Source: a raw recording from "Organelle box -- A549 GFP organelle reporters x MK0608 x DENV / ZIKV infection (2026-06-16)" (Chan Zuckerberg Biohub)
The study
Live A549 human lung adenocarcinoma cells, each well with one GFP organelle marker and one mCherry virus reporter, are filmed with or without dengue or Zika virus, and with either MK-0608 (an inhibitor of viral genome replication) or its solvent DMSO.

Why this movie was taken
It is one of 16 fields of well C1, dengue virus with DMSO, in a collection that compares infected and uninfected, drug-treated and vehicle wells. Nobody chose it for what it shows. Top left: GFP-SEC61B (endoplasmic reticulum), a maximum projection that may not span the whole cell depth. Top right: label-free phase, one plane. Bottom left: mCherry pAL40, a dengue infection sensor; from general knowledge, not the record, such sensors are anchored in the endoplasmic reticulum and are released to the nucleus if the viral protease cuts them. Bottom right: merge, GFP green, mCherry magenta. Spinning-disk confocal, 0.353 µm per pixel. Four frames, at 0, 6, 12 and 18 h after the first; filming began a few hours after virus was added, dose not given. Cells can move, divide or detach unseen between frames. Gamma 0.7, fixed contrast; bright parts can saturate. No bleaching, drift or focus correction.

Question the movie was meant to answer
Do the distributions of the sensor and the endoplasmic reticulum marker, or the cells themselves, change over 18 h in this well, and if so, when and in which cells?

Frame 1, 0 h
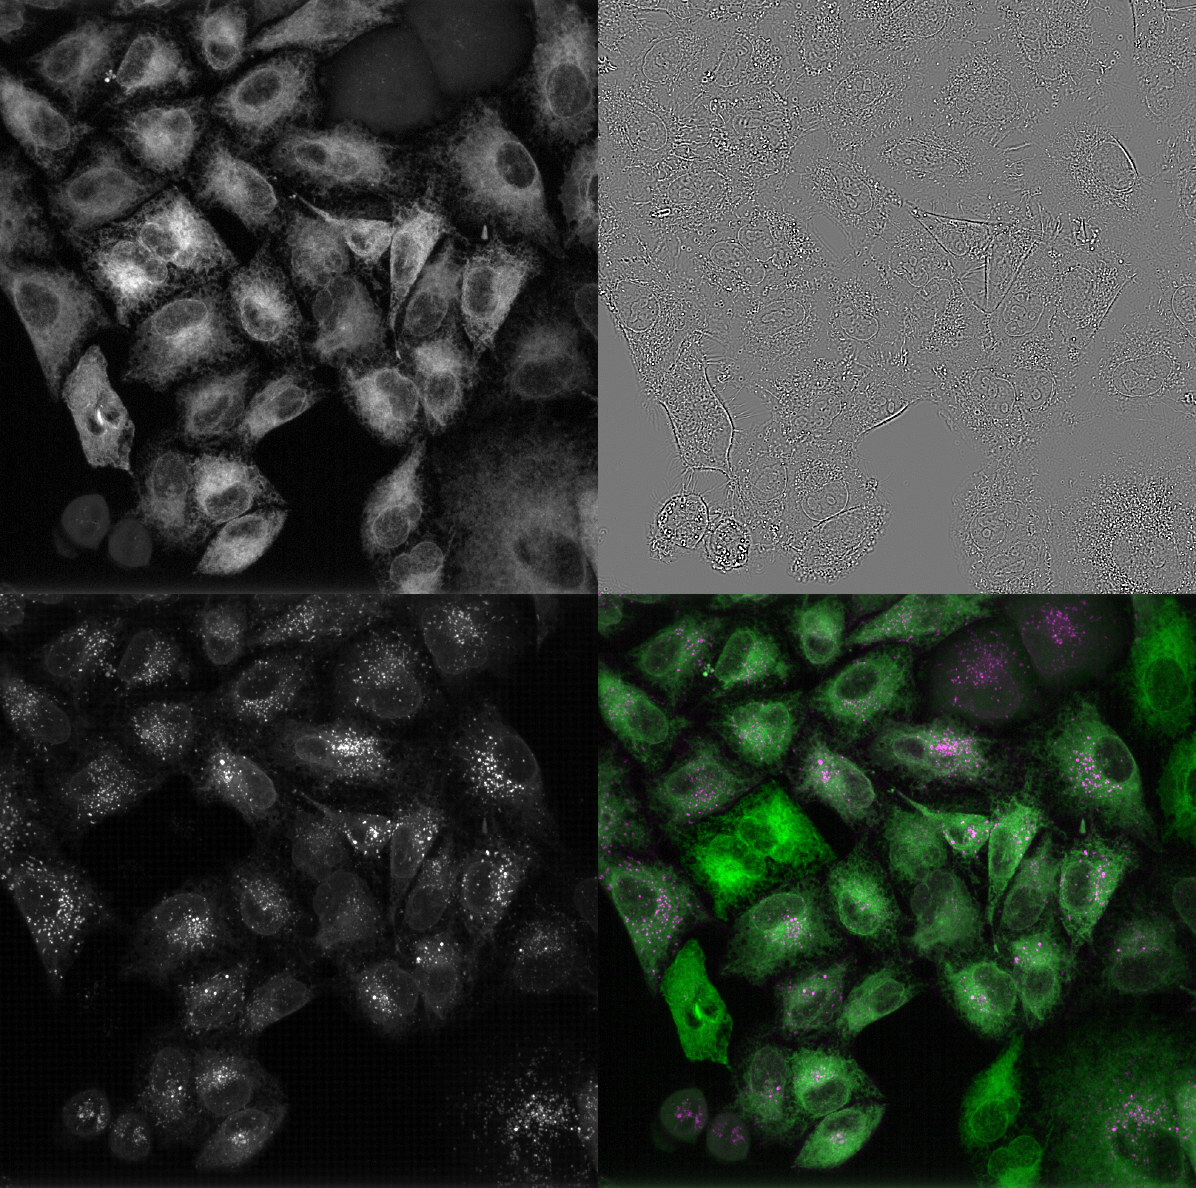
These A549 cells keep a continuous endoplasmic reticulum (ER), which GFP-SEC61B, a membrane protein of the translocon, outlines as a nuclear envelope rim, dense perinuclear membrane and a lacy peripheral network. Dengue is known to translate its polyprotein on this membrane, cleave it with the NS2B-3 protease and remodel the ER into replication compartments. The sensor exploits that step: intact, it should stay on the ER; cut, its mCherry should enter the nucleus. With DMSO only, nothing here blocks replication.

At this first time point most cells look uncut. The sensor gives a faint ER-like haze and nuclear rim, and most nuclei are no brighter than the cytoplasm. Its strongest signal is in perinuclear puncta, which uninfected wells also show, so they are not a sign of infection. They are probably lysosomes holding mCherry after normal turnover, since mCherry resists acid quenching [PMC3931630], though no lysosome marker tests this.

The population is mixed. The brightest ER cells show almost no sensor and cannot report protease. One of them, elongated and still spread, has no nuclear outline in the ER signal or in phase, and its ER is excluded from two dark areas with a bright strip between them. It is probably dividing, since uninfected wells contain similar cells. Two large cells have puncta but little GFP. Most cells are spread and attached; two small rounded neighbours could be recent daughters or dying cells. Infection is therefore not yet evident, but early replication without detectable cleavage remains possible.

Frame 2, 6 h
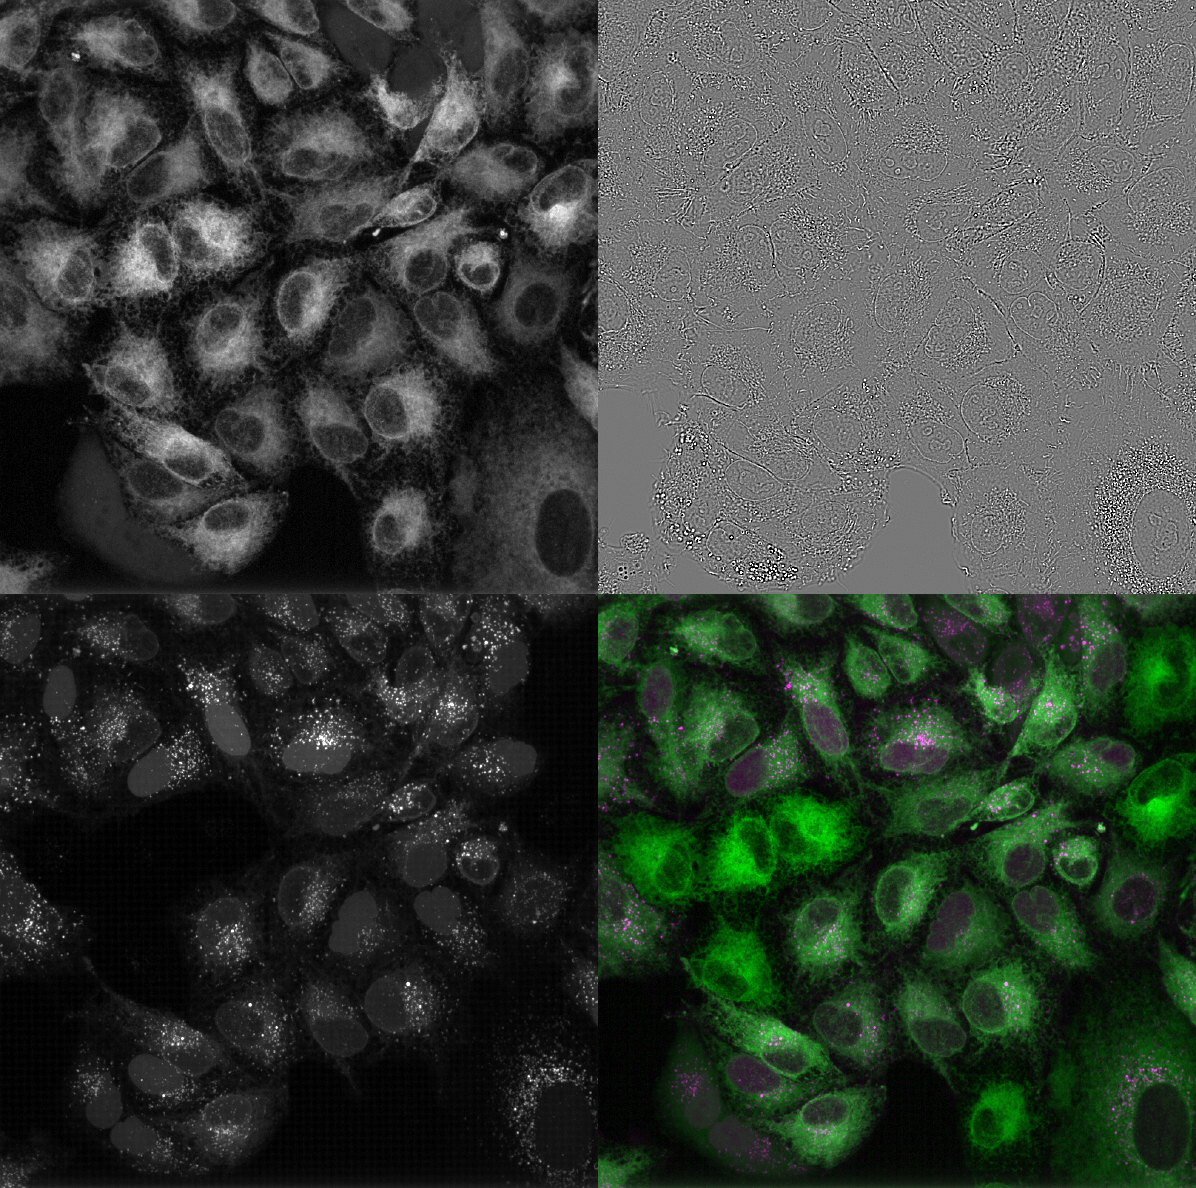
Dengue protease has probably become active in much of this population between 0 and 6 h. More than a dozen nuclei now hold an even mCherry signal brighter than their cytoplasm, as expected if NS2B-3 at the ER cuts the sensor and the freed fragment is imported. Uninfected wells show no such filling at the same time, so background cleavage is an unlikely cause. In U2OS cells a similar ER-anchored reporter began entering nuclei about 8 h after dengue infection [PMC9640912], which fits this timing. The onset is uneven: some neighbours have strongly filled nuclei, while others, including a compact cell with a dense ER ring, remain unfilled, probably reflecting differences in viral entry, replication or sensor level.

Perinuclear puncta persist beside filled nuclei, so they are a separate pool from the released fragment. In cells with filled nuclei the ER keeps its nuclear rim and lacy periphery; cleavage there has come before any gross ER change, though replication compartments would be too small to resolve. Two sensor-negative cells at the edge of the field already carry a dense ER patch against the nucleus. They may be infected, but without sensor their order of events cannot be read.

Where the rounded pair sat, spread low-GFP cells with filled nuclei now lie, favouring living cells, perhaps recent daughters, over dying ones.

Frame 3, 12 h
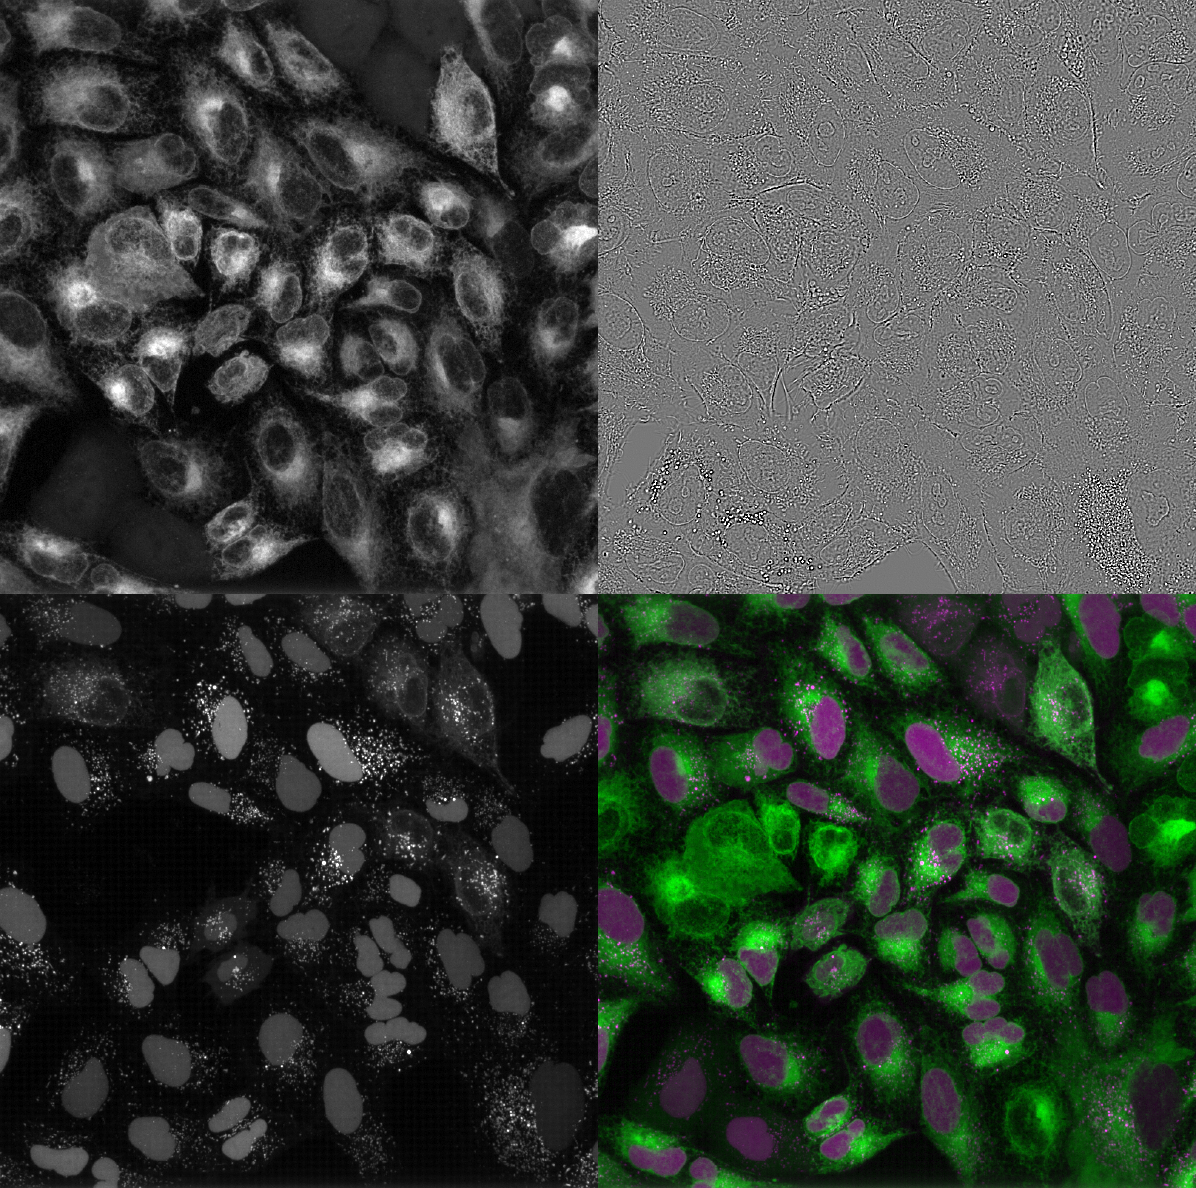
Infection is probably detectable in most of the population by 12 h and is now reshaping the ER. All but about six sensor-bearing cells outside division have evenly filled nuclei, mostly brighter than at 6 h, while their ER haze has faded, as expected when protease cuts most of the sensor pool. This could be late onset after the first exposure rather than spread from cell to cell. In the MK-0608 wells far fewer nuclei are strongly filled by now, so the rise seems to depend on viral genome replication.

SEC61B membrane has gathered into a dense patch against the nucleus in many of these cells, sometimes beside an indented nucleus, leaving a thinner periphery. Cleavage thus preceded this change at the population level. Uninfected cells crowd in the same way without forming such patches, so crowding alone does not explain them. Zika and dengue are known to concentrate ER in perinuclear main replication compartments [PMC10754076], so the patches probably reflect that, though ER stress could contribute. Several sensor-negative cells also have patches, hinting at infection the sensor cannot report.

The few cells that retain ER-like sensor and dark nuclei are mostly spread and keep a more even ER, linking the two changes. Two small neighbours near the centre differ: their sensor is diffuse through the cytoplasm and about three times brighter in the nucleus. They are probably daughters of an infected cell that has just divided, now re-importing fragment that was released when the nuclear envelope broke down, though incomplete import is also possible.

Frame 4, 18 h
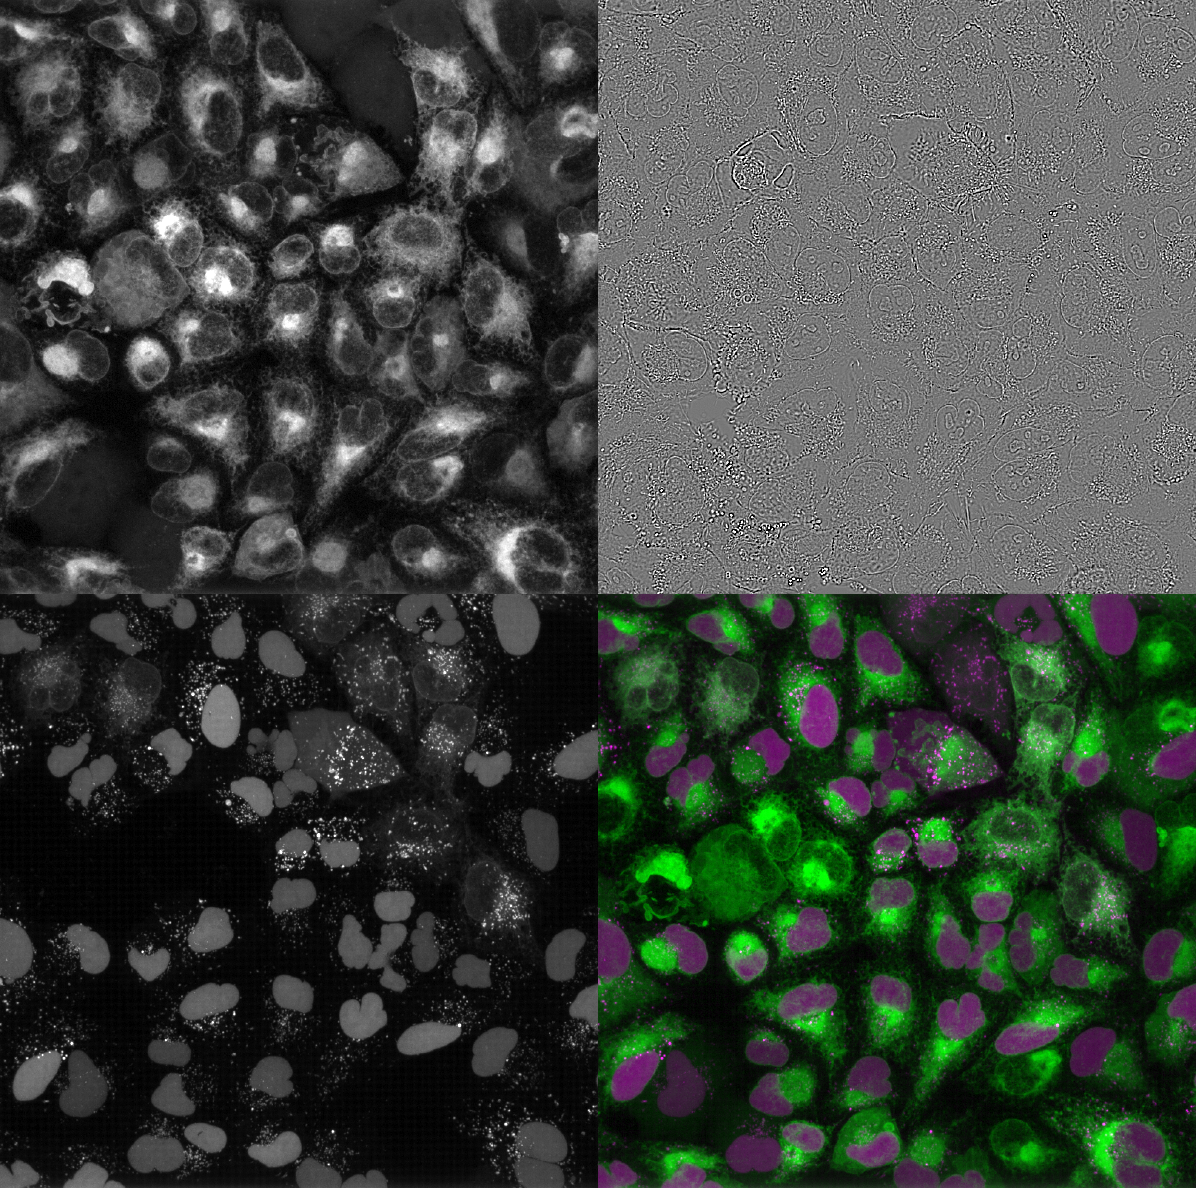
The ER of most infected cells has probably been remodelled further. SEC61B membrane that formed loose patches at 12 h is now often a compact, rounded mass, roughly 10 µm across, beside a kidney-shaped or lobed nucleus, with a thin network left outside. Uninfected wells at this time show no such masses, and MK-0608 wells with many filled nuclei show few, so the mass seems to need more viral replication than sensor cleavage does. Uninfected cells also have some indented and lobed nuclei, so the mass may deform the nucleus or simply settle in an existing hollow. Nuclear sensor is only about a sixth brighter than at 12 h, suggesting that cleavage is largely complete.

About eight cells, in one pair and one strip of neighbours, keep ER-like sensor, dark nuclei and lacy ER, which strengthens the link between cleavage and remodelling. They may be uninfected or at an early stage.

A few cells have lost their nuclear outline. One wedge-shaped cell, probably the puncta-rich cell with the bright nucleus at 12 h, has diffuse sensor throughout and a clump of rod-like material in phase, as dividing cells in uninfected wells do. A sensor-negative cell with a bright ER mass beside a dark cavity has similar rods in the cavity. Both are probably in mitosis, with the ER mass persisting and the wedge's nuclear fragment released, though a ruptured envelope or early death is not excluded. The clearest possible damage is one cell whose ER mass coincides with a raised, vacuolated body in phase, beside a filled nucleus. Most cells remain attached, so ER remodelling precedes widespread death.

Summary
A549 cells make a SEC61B-bearing ER on which dengue translates its polyprotein, replicates and deploys NS2B-3 protease. Cutting of the ER-anchored sensor should free mCherry to enter the nucleus. At 0 h, cells had ER-like sensor, separate perinuclear puncta and almost no filled nuclei. By 6 h, more than a dozen nuclei were filled while their ER stayed lacy, so cleavage came before visible ER change in those cells; two sensor-negative cells already had a dense ER patch. By 12 h, most sensor-bearing nuclei were filled, their ER haze had faded and SEC61B had gathered into dense juxtanuclear patches in many cells. By 18 h, many patches were compact, rounded masses, often beside indented nuclei. Uninfected wells showed neither change. MK-0608 wells filled their nuclei later and formed few masses. This fits viral translation and cleavage followed by replication-dependent remodelling of perinuclear ER, but markers for viral proteins or RNA are absent. A minority kept intact sensor and lacy ER to the end. Some cells probably divided while infected, spilling nuclear sensor into the cytoplasm, and most stayed attached.

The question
Yes, both distributions change. Sensor moves to nuclei between 0 and 6 h in some cells, and by 12 h in most sensor-bearing cells. The ER condenses beside nuclei mainly between 6 and 12 h, and more compactly by 18 h, mostly in cells with filled nuclei but also in several that lack sensor. A cluster of unfilled cells keeps a lacy ER. Obvious cell damage is rare: at 18 h one cell is raised and vacuolated, and two without a nuclear outline are more likely dividing than dying. Six-hour gaps prevent reliable tracking, so the order is established for the population, not for each cell. Uninfected and MK-0608 fields support a viral cause, but only one well of each condition was compared.

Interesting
1. Uncut cells at 18 h, about eight, lie largely next to one another, in a strip and a separate pair. The pair may be daughters of a single unfilled cell seen near there at 12 h. They could be late infections, a resistant lineage or neighbours protected by interferon. The clustering is visible but rests on few cells, so the cause is a guess. Testing: compare clustering with random across the 16 fields, stain for viral envelope and an interferon-induced protein, and block JAK signalling.

2. Sensor-negative cells also form ER masses, so a detectable sensor is not needed for the mass. Such masses are absent from the uninfected fields and few in the MK-0608 fields, even where many nuclei have filled by 18 h. SEC61B shape might therefore report a later, replication-dependent stage of infection than cleavage does. I am fairly sure of the pattern, less of its cause. Testing: stain for NS3 and double-stranded RNA, and score masses against nuclear sensor across all wells and MK-0608 doses.

3. Nuclei often indent where the ER mass sits, but uninfected cells also have indented and lobed nuclei, so the mass may press on the nucleus or settle in an existing hollow. In Zika infection, replication compartments moved toward the nucleus without needing microtubules or actin [PMC10754076], although cytoskeletal inhibitors reduced Zika replication in another study [PMC10766649]. Testing: film every few minutes with a nuclear label, compare nuclear shape before and after the mass forms, and perturb microtubules or actin after infection.

